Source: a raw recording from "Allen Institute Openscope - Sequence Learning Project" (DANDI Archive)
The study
Head-fixed mice on a running wheel passively watch three 2 s natural movie clips (A, B, C) while two-photon microscopy images four visual cortical areas at two depths each. Random-order sessions come before and after training on A-B-C. It asks whether cortical neurons come to predict a learned sequence, and whether this is common to several areas.

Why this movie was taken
One recording of many, not chosen for its content; a random-order session with no earlier training on record. Awake female mouse 688425, 142 days old (Cux2-CreERT2;Camk2a-tTA;Ai93), posteromedial visual cortex (PM), 175 µm deep, 36 min into the session. GCaMP6f in upper-layer excitatory neurons brightens when a cell fires. Left: fluorescence, fixed contrast. Right: same field, dF/F against each pixel's clip median, 0% black to +81% white; more smoothed, flickering speckle is noise. 142 frames, about 0.42 s apart, each averaging 4 raw frames; 0-59.32 s; 1.2 µm pixels; motion-corrected by the authors. Stimuli change every 2 s, from 0.7 s: A A C C B B A C grey C grey grey C C grey grey C A B grey C A A A B A grey A grey C (the clip opens during a C). Mean running speed per 3 s: 0-21 cm/s, lowest around 15-24 s.

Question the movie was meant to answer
Which cells, if any, change brightness, when, and is there any relation to the clips, grey screen or running?

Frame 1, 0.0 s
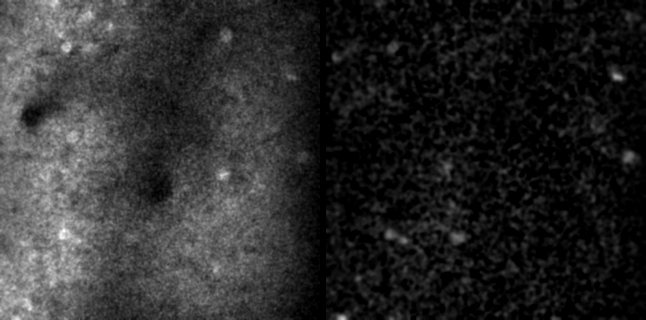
The field holds upper-layer excitatory neurons of posteromedial visual cortex, a higher visual area that receives input from primary visual cortex and, as other work shows, is also modulated by locomotion and arousal. When one of these cells fires, calcium enters through voltage-gated channels, binds GCaMP6f and brightens it. The signal rises quickly but decays over hundreds of milliseconds, so at 0.42 s per frame it reports bursts rather than single spikes. The random order of clips and grey screens will test whether cells follow a particular clip, the grey screen or running, before any sequence training on record.

Clip C is on, and activity is already sparse: a few scattered cells stand above their own clip medians, including two near the lateral edge of the field opposite the bright side, a pair of neighbouring spots, and another spot a short way from that pair. Some match round somata in the fluorescence; smaller ones could be dendrites. Most of the tissue sits at baseline, where diffuse glow probably comes from labelled dendrites and axons, and the dark patches are probably blood vessels or their shadows. Because these cells may have started firing before the clip opened, this single frame cannot tie them to C.

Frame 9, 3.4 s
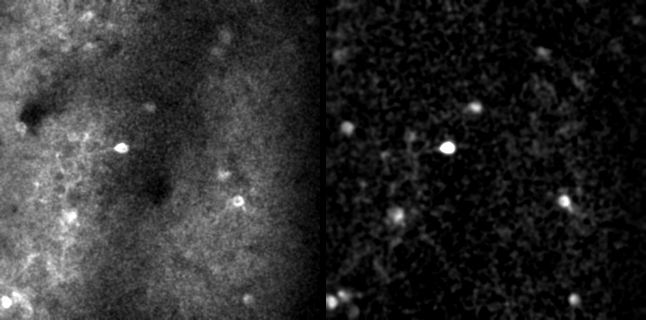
Several neurons now fire during both of two back-to-back presentations of clip A, as expected of cells driven by that movie. The cell between the two dark vessel-like patches is silent at 0.4 s, rises from 0.8 s, peaks about 0.6 s into the first A and fades by 2.1 s. It then rebounds at 2.5 s, around the switch, and is strongest at 3.4 s, in the second A. A cluster in the far corner of the bright tissue and a cell near the opposite edge also fire early in each A, without that rebound. A broader soma in the bright tissue peaks later, at 1.7 and 3.4 s.

As the first A ends, at 2.5 s, a different neuron at the edge of the bright tissue, near the vessel, flares and is gone by 3.4 s; a fainter one lights near the opposite upper edge. A late scene may recruit its own group.

Other cells differ between repeats: the ring-shaped cell, whose dark centre is probably its indicator-poor nucleus, is bright only at 3.4 s, and one beside the vessel joins at 2.9 s. The spots at 0.0 s had mostly faded by 0.4 s, so they were not sustained C responses. Two repeats cannot exclude running or arousal.

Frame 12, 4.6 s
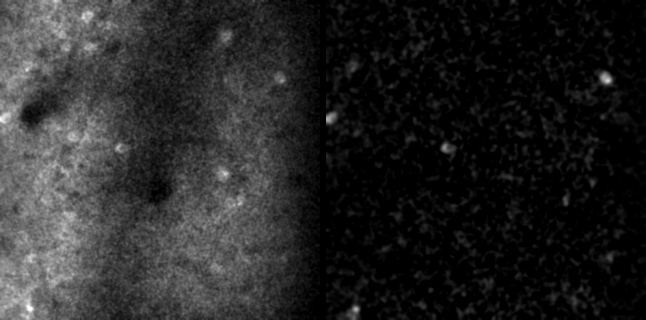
Activity is handed from the early-A group to a few other neurons as the second A plays on. Several of the cells bright at 3.4 s, about 0.7 s into the clip, are falling: the corner cluster and the cell beside the vessel are near baseline by 3.8 s, while the ring-shaped cell and broader soma dim over the next two frames. This fits brief bursts followed by calcium clearance and GCaMP6f decay. The cell near the far lower edge stays bright until 4.2 s. The cell between the vessel-like patches is still very bright at 3.8 s, then fades but is detectable at 4.6 s. Both outlast their first-A responses, so they probably fired longer this time.

The edge neuron near the vessel rises from 4.2 to 4.6 s, and another near the opposite edge appears at 4.6 s. Both also lit at 2.5 s, 1.8 s into the first A, so a late scene in A probably drives them. A neuron at the bottom edge flashes at 4.2 s without an earlier match, so spontaneous firing is possible there. C starts at about 4.7 s, so frame averaging could admit only its very beginning; a C response is unlikely.

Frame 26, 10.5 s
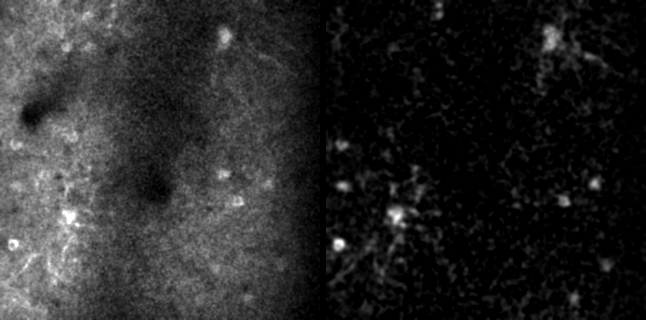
Different neurons take over as the movie changes from A to C and then to B. In the lower bright tissue, one of the pair lit at 0.0 s, 1.3 s into the opening C, is intense at 5.9-6.3 s and bright again at 8.0 s, 1.2-1.3 s into each C, so a late-C scene probably drives it. As each C ends (6.7 and 8.8 s), its partner, a cell above the upper vessel-like patch and the edge cell near the vessel flare; the edge cell therefore is not exclusive to late A. The cell between the patches also flares at 5.9 s, so it does not need A.

The neuron near the top edge lights its soma and branching dendrites about 0.8-0.9 s into each C (5.5 and 7.6 s), but fires again late in B at 10.5 s. Its dendritic calcium probably enters as spikes back-propagate from the soma, though local dendritic events could contribute. A very bright cell fires at 7.2-8.4 s, after only a brief flash at 6.3 s.

In B, the ring-shaped cell beyond the lower patch, seen in A at 3.4 s, is active by 9.7 s with a neighbour; by 10.5 s the broader soma of early A lights up with several dendrites.

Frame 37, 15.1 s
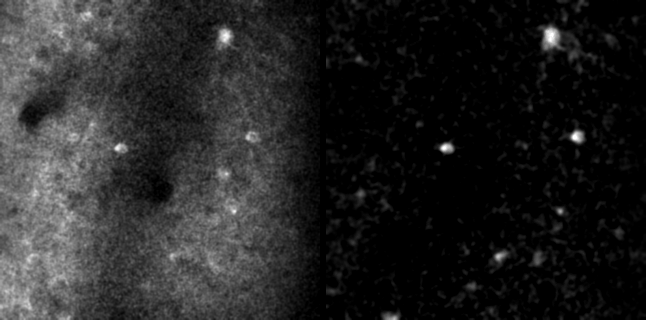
B and A responses now repeat as the second B gives way to A. The neuron with several dendrites, bright 1.8 s into the first B, fades by 11.4 s, then flares again with its branches at 12.6 s, 1.9 s into the second B. That points to drive by a late scene in B. It stays bright to 13.9 s, and because it also fired early in both previous As, the new A may add to its signal. The pair beyond the lower vessel-like patch glows through much of both Bs and is gone by 13.5 s. A small cell in the bright tissue peaks 1.4-1.5 s into each B. The ring-shaped cell at the edge also returns, but peaks at 13.0 s, just after the second B.

The corner cluster and the cell near the far lower edge rise again 0.3 s into A. The cell between the vessel-like patches, undetectable at 12.6 s, is intense 0.8 s into A, its third A response; it dips at 14.7 s and rebounds at 15.1 s, which needs new spikes in early C. The top-edge neuron fires late in B, stays bright through A and also rebounds at 15.1 s. A far-side cell appears then, only 0.4 s into C and near a slowdown in running, so its cause is unresolved.

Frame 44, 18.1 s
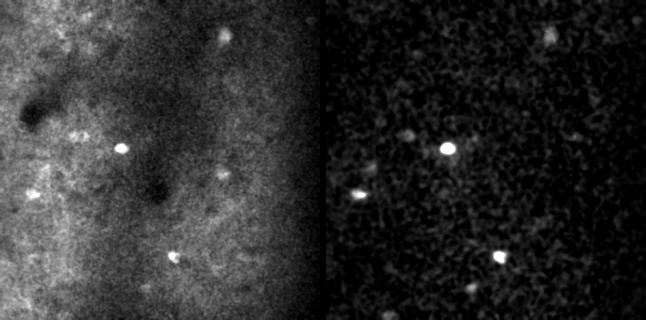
As clip C gives way to grey, at about 16.7 s, firing moves to a different set of neurons. The cell between the vessel-like patches loses its early-C signal by 15.6 s, then rises at 17.2 s, about 0.5 s into grey, and is intense at 17.7 and 18.1 s, so it needs none of the clips. The switch to grey, slower running with a change in arousal, or spontaneous firing could each explain the new burst.

A cell in the bright tissue joins by 17.2 s, and one below the lower patch, briefly lit in early C, grows until 18.1 s. The bottom-edge neuron peaks earlier, at 17.2 s, and dims. These three were mostly quiet while the mouse ran; running has now almost stopped, so low arousal may favour them.

The top-edge neuron dims gradually. The far-side cell stays bright through C and keeps a weaker signal until 17.7 s, too long for GCaMP6f decay alone, so it probably kept firing into grey. A crescent-shaped cell is bright only from 15.6 to 16.4 s. Such intense, staggered somatic rises are hard to explain by a shift in depth.

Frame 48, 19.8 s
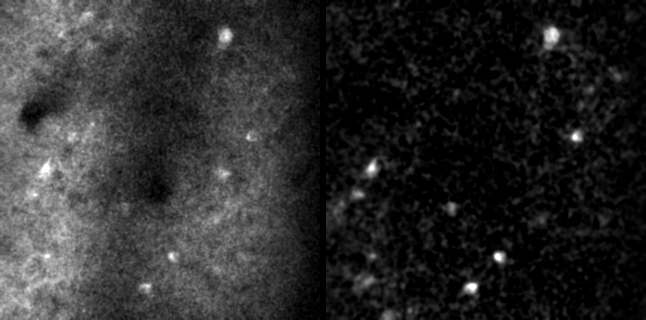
Firing shifts to new neurons as grey gives way to C at about 18.7 s. The cell between the vessel-like patches drops from 18.5 s, while grey is still on, and is nearly gone by 19.4 s. Its burst therefore ended before C, and the fall is mostly calcium clearance and GCaMP6f decay. The neuron below the lower patch behaves differently: it stays bright across the switch until 19.4 s, so it probably kept firing, then weakens.

The top-edge neuron, dim in late grey, rises at 19.4 s and again at 19.8 s, 0.7-1.1 s into C. That timing resembles its earlier C responses and supports a C drive, though not an exclusive one. The ring-shaped soma on the far side, which lit 0.4 s into the previous C, flares again at 19.4 s and is already fading by 19.8 s, a first repeat for an early-C response, although it stayed dark in the two Cs before that. By 19.8 s a tapered cell in the bright tissue joins, and the neighbour of the lower neuron, active since 17.7 s, peaks. Running is near its lowest, so a running bout is an unlikely cause, but arousal and spontaneous firing remain possible.

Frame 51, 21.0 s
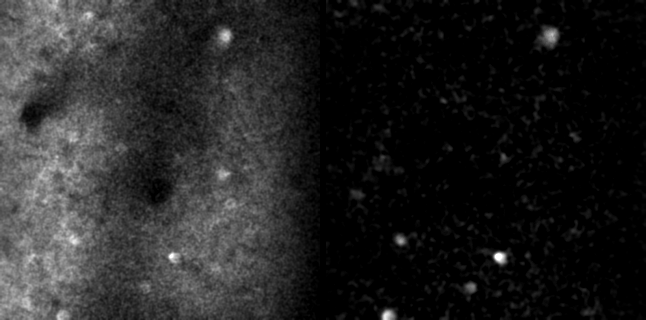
Firing thins out late in clip C, then a smaller group takes over around the switch to grey at about 20.7 s. The tapered cell and the ring-shaped far-side soma lose most of their signal by 20.2 s and are near baseline by 20.6 s, so their bursts ended during C. The fall reflects calcium clearance and GCaMP6f decay; a small depth shift could add to the simultaneous dimming.

The top-edge neuron dims only slowly, so it probably kept firing through much of C. The bottom-edge neuron and a cell in the lower bright tissue have risen by 20.6 s, before grey, so grey cannot have started them. Of the two neighbours below the lower patch, the one nearer it nearly fades by 20.6 s, then rebounds at 21.0 s, which needs new spikes; the other recovers weakly. At only 0.3 s into grey, the rebound could follow late C, C's offset or spontaneous firing, and the low running speed argues against a running bout.

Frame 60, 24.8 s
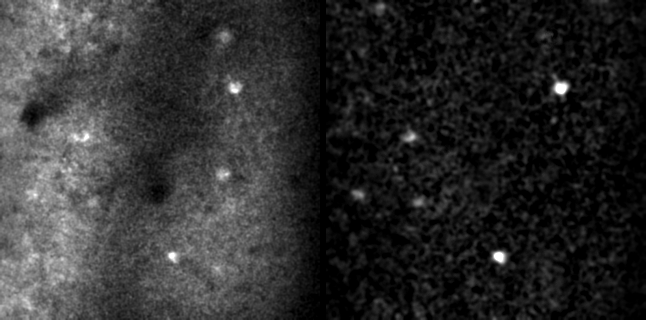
Firing continues through about four seconds of grey, so these neurons need no movie. The neuron below the lower patch, nearer of the two neighbours, stays bright throughout; GCaMP6f decays in well under that time, so it must keep spiking. Its neighbour fades by 22.3 s. The top-edge neuron sinks slowly without a new peak, consistent with the end of a C-related response, though it is not exclusive to C.

A ring-shaped soma below the top-edge neuron, dark until now, fires twice with similar timing. It appears at 22.3 s, about 1.6 s into the first grey, peaks at 22.7 s and nearly fades; it rises again at 24.4 s, about 1.6 s into the second, and is intense at 24.8 s. The second rise began before C, so it may be driven by grey itself, although early C could add to the peak and two events could be chance.

Other cells fire in short bursts. One in the bright tissue peaks at 22.3 s, one at the upper edge at 22.7 s, and the bottom-edge neuron weakens, recovers, then fades by 23.6 s. Diffuse signal rises by 24.4 s, before C, as running leaves its lowest stretch: probably arousal-linked neuropil activity, or a depth shift.

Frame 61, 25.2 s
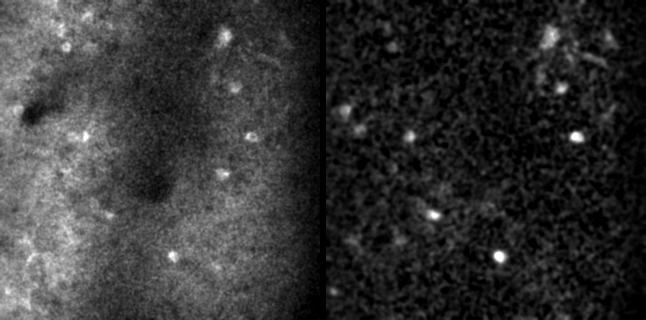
Clip C, now about 0.5 s old, again recruits the top-edge neuron: its soma brightens from a faint remnant, and nearby dendrites, probably its own, light up with it. This is the fifth C in which it rises within about a second of onset, which strengthens the link to C even though it also fires in B. The dendritic calcium fits back-propagating spikes.

The far-side ring-shaped soma goes from undetectable to intense in one frame. It occupies the place of the soma that flared early in the two previous Cs, at 15.1 and 19.4 s, so an early-C scene probably drives it. A cell beside the lower vessel-like patch flares too, and a small spot next to the upper patch brightens.

The ring-shaped soma below the top-edge neuron falls as C replaces grey, as expected of a cell that fires to the blank screen. The neuron below the lower patch stays bright from grey into C, showing no clear dependence on either. The dark patches brighten together with the tissue, while the arrangement of its cells stays the same, so a rise in diffuse neuropil signal probably adds to some of these changes; a small depth shift is also possible.

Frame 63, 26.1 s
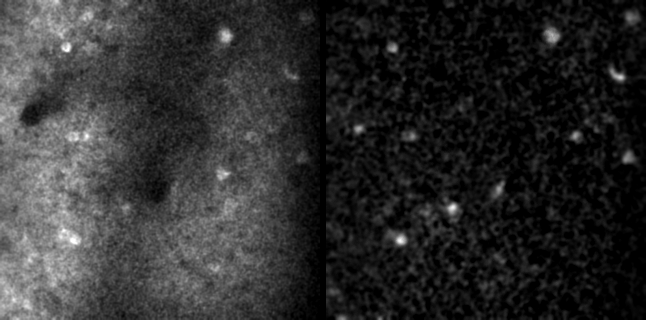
As clip C runs on, the early-C group gives way to late-C neurons. The far-side ring-shaped soma stays intense at 25.7 s and is much dimmer by 26.1 s, 1.4 s into C, so its burst probably ended around 1 s into the clip; calcium clearance and GCaMP6f decay then dim it. The top-edge neuron's soma stays lit while its nearby dendrites fade, as expected if calcium clears faster from thin processes or its firing has slowed.

At 26.1 s a crescent-shaped cell at the far edge flares with a second cell on that edge and one of the pair in the lower bright tissue. All three were lit at 0.0 s, also 1.3 s into a C, and the last two fired at the same point in the C at 4.7 s. A late-C scene therefore probably recruits them together. The crescent is not the cell that flared at 16.0 s, which lies well below it.

The neuron below the lower patch, active through grey, drops steeply by 25.7 s and is nearly gone by 26.1 s, so its long bout of firing has stopped. Near that patch, the cell bright at 25.2 s fades as a neighbour lights up. A change in arousal could still contribute.

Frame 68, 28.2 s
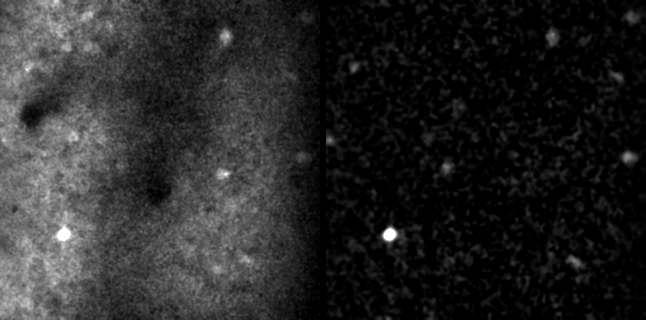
Back-to-back presentations of C now give a useful repeat. The far-side ring-shaped soma is silent by 26.5 s, after its first-C burst, then flares at 27.3 s, about 0.6 s into the second C that began near 26.7 s, and is weak at 27.8 s. Matching its earlier delay of about 0.5 s, this makes drive by an early-C scene more likely. The top-edge neuron also brightens again, from a low at 26.9 s to a smaller new peak at 27.3 s.

The far-edge crescent and two neighbours dim together by 26.5 s; late in the second C, at 27.8-28.2 s, one neighbour is clear again and the other sites are weakly lit. That repeat favours a late-C scene.

In the lower bright tissue, two adjacent somata keep different times. One builds through the first C, peaks at 26.9 s, as the clips switch, and fades. The other, weak late in the first C, erupts at 28.2 s, 1.4 s into the second, close to its timing in earlier Cs. A cell above the upper vessel-like patch also peaks at 26.9 s after building up through the first C, much as it flared at earlier C endings, and a cell further below it flashes for that one frame.

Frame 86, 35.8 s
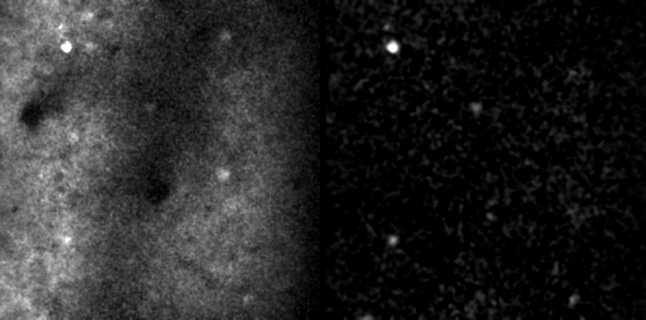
Most neurons fall quiet through two grey screens, while one fires: the ring-shaped soma below the top-edge neuron. It appears at 29.0 s, is bright from 29.9 to 31.6 s with peaks in both greys, and fades by 32.4 s. It fired in both previous greys too and has stayed dark through the clips, apart from signal carried over into C, so a grey preference is now likely, although it missed the grey at 16.7 s. The late-C cell in the lower bright tissue is lost in the background by 29.4 s, and the top-edge neuron fades by 32.0 s.

When C returns at about 32.7 s, the far-side ring-shaped cell and the spot beside the upper patch flare at 33.2 s, 0.5 s in. Late-C cells follow at 33.7-34.1 s: the lower bright-tissue soma, one at the bottom edge and one at the far edge. The top-edge neuron shows no clear rise, which weakens its C link.

As C gives way to A, the cell above the upper patch becomes intense at 34.9 s, already 0.1 s into A, and stays so to 35.8 s. It also flared at earlier C endings, so late C or its offset is a likelier drive than A. The far lower-edge cell rises with A, as in every earlier A, but nothing comparable appears between the patches, so that cell is unreliable.

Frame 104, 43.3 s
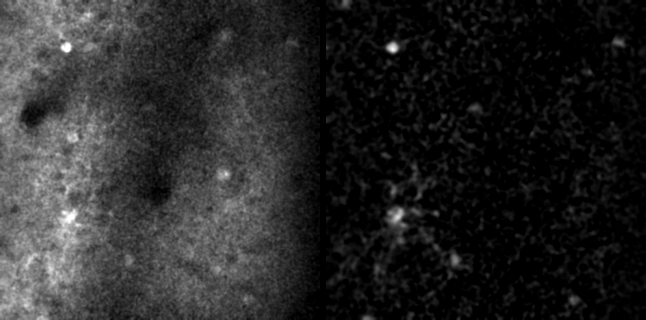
Small sets of neurons return in turn as A, B, grey, C and A play. At 36.6 s, late in A, the edge cell near the vessel, the cell near the opposite upper edge and one above the upper patch light together; the first two did so late in the first two As. In B, the ring-shaped cell and its neighbour beyond the lower patch fire from 37.4 s, a small bright-tissue cell at 38.3 s and the branched neuron at 38.7 s, matching the earlier Bs; they have mostly faded by 39.5 s. The soma below the top-edge neuron rises at 40.4 s, late in grey, again before C.

C brings the spot beside the upper patch at 41.2 s, then the late-C soma in the lower bright tissue at 42.1 s. The far-side ring-shaped cell stays dark, so its C response is not invariable.

The cell above the upper patch, undetectable since 37.0 s, is intense at 42.9 s, the C-to-A switch, before an A response could be strong. By 43.3 s the far lower-edge cell and a weak cell between the patches return, shared with earlier As; the weak cell is not the early A-linked one but lies above it, and also fired at 3.4 s. The neuron with radiating dendrites, which marks late B, fires too, as it did early in the first three As.

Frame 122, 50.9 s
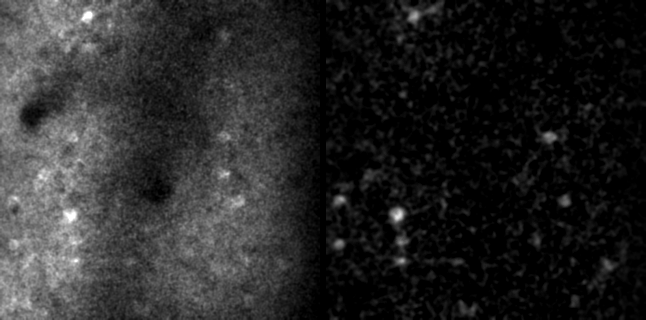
Three A presentations in a row separate early-A from late-A neurons, which suggests that different scenes within the clip recruit different cells. The cell near the far lower edge, lit at 43.3 s, fires again at 45.0 and 47.1 s, 0.3-0.4 s into the second and third A, with two weaker cells near the upper edges. The edge cell beside the vessel and a soma above the upper patch, distinct from the one at 43.3 s, fire late instead, strongly at 44.6 and 48.4 s. A far-side cell shares those times. At the end of the middle A, near 46.3-46.7 s, all three light again, the edge cell weakly, so every A draws this late response; the far-side cell's signal at 47.1 s is its decay.

B nearly silences both groups and recruits its own: the ring-shaped cell beyond the lower patch from 49.6 s, a small bright-tissue cell at 50.1 s and the neuron with radiating dendrites at 50.5 s, 1.7 s into B. All have repeated across the four Bs. At 50.9 s, just after B, a cluster in the lower bright tissue is lit and a neuron at the upper border of the bright tissue flashes. The top-edge neuron active earlier stays dark, so its late-B firing is not constant.

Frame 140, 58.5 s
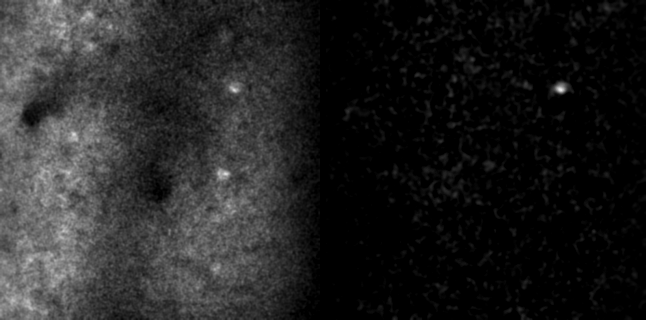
Firing becomes very sparse over the last A–grey–A–grey stretch, but the remaining bursts still keep clip time. The late-B neuron in the lower bright tissue dims by 52.2 s as a neighbour lights up, and fades in grey. It returns at 55.1-55.5 s, early in the next A, along with the cell near the far lower edge, which is strong 0.3 s in, its ninth A of nine. Late-A cells follow: the far-side one at 52.6-53.0 s and again at 56.8 s, with the edge cell and the one above the upper patch weaker.

A cell between the vessel-like patches, the early A-linked one, is intense at 53.4 s, 0.7 s into grey. That resembles its grey burst at 17.2 s, but it is silent 0.5 s into the next grey and weak in A at 55.5 s, so its link to either is unreliable.

The ring-shaped soma below the top-edge neuron is the steadiest grey cell. It builds from 53.9 s to a peak at 54.7 s, fades in A, and fires again at 58.1-58.5 s. It has now fired in seven of eight greys, usually late, and otherwise only as a clip begins. Drive by the blank screen, or release from suppression by the clips, is likelier than spontaneous firing.

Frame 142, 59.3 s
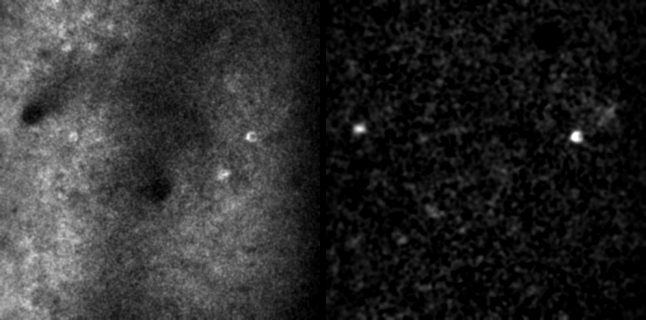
The return of clip C at about 58.7 s recruits the far-side ring-shaped early-C neuron. It is silent 0.2 s into C but intense at 59.3 s, about 0.6 s in, matching its flares 0.4-0.7 s into five earlier Cs and making an early-C scene the likeliest drive, although it stayed dark in three others. Its dark centre fits a nucleus with little indicator, and its compact signal is hard to explain by a whole-field shift. The top-edge neuron shows no clear rise, which further weakens its C link.

A spot next to the upper vessel-like patch lights at the same moment. It also lit 0.4 s into the Cs at 25.2, 33.2 and 41.2 s, so it is probably another early-C response, from a soma or process that is faint in the fluorescence, and not an artefact of the vessel edge.

The grey-preferring soma dims by 58.9 s and is nearly gone by 59.3 s, so its burst ended around the switch and the calcium cleared. Overall, firing is sparse, but many of the active cells keep to one moment of a clip or to grey, alongside others that are variable or active mainly while running was slow.

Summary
Upper-layer excitatory neurons in PM receive visual and state-related input. When they spike, calcium entry brightens GCaMP6f, which then decays over hundreds of milliseconds. Here firing was sparse, and the active group followed the stimuli. The far lower-edge cell fired early in all nine As; a far-side cell fired at the end of eight. A branched neuron fired late in all four Bs and, less strongly, early in most As; a ring-shaped cell and its neighbour beyond the lower patch marked B. One lower bright-tissue soma fired late in six of eight full Cs, and the far-side ring-shaped soma early in six of nine. The soma below the top-edge neuron fired in seven of eight greys. The cell between the patches, active early in the first three As, later burst in grey. The top-edge neuron was active until about 32 s, and the neuron below the lower patch from about 17 to 25 s.

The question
Largely answered for the stimuli. About 30 of 75 active spots, a few sharing a cell, repeat with clip or grey timing beyond chance (shuffled stimulus order, p < 0.005), and none do when traces are shifted against the stimuli. The same field four days later, after training began, shows the same preferences in the early-A, late-A, B, late-C and grey cells. Running is less clear: more cells were active when it was slow (correlation about -0.46, p about 0.07), but that rests on one slow episode. Cell arrangement held steady, so depth shifts explain little. One random-order minute cannot show learned prediction.

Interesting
1. Cells fire at fixed moments within a clip, such as early or late A, suggesting tuning to scenes rather than whole clips. AM-PM neurons have several such movie fields each (PMC10619982). Fairly confident; play scenes alone or reordered.

2. One soma fires in grey, usually more than a second in, and stops as clips begin. It may be suppressed by the clips or driven by the blank screen. Confident of the preference, not the cause; vary grey duration and luminance.

3. The neuron below the lower patch and several others fire almost only in the slowest running. In PM, running often accompanies lower activity (PMC8967903), so low arousal may favour them, or they may drift spontaneously. Low confidence; compare whole-session activity with running and pupil size.

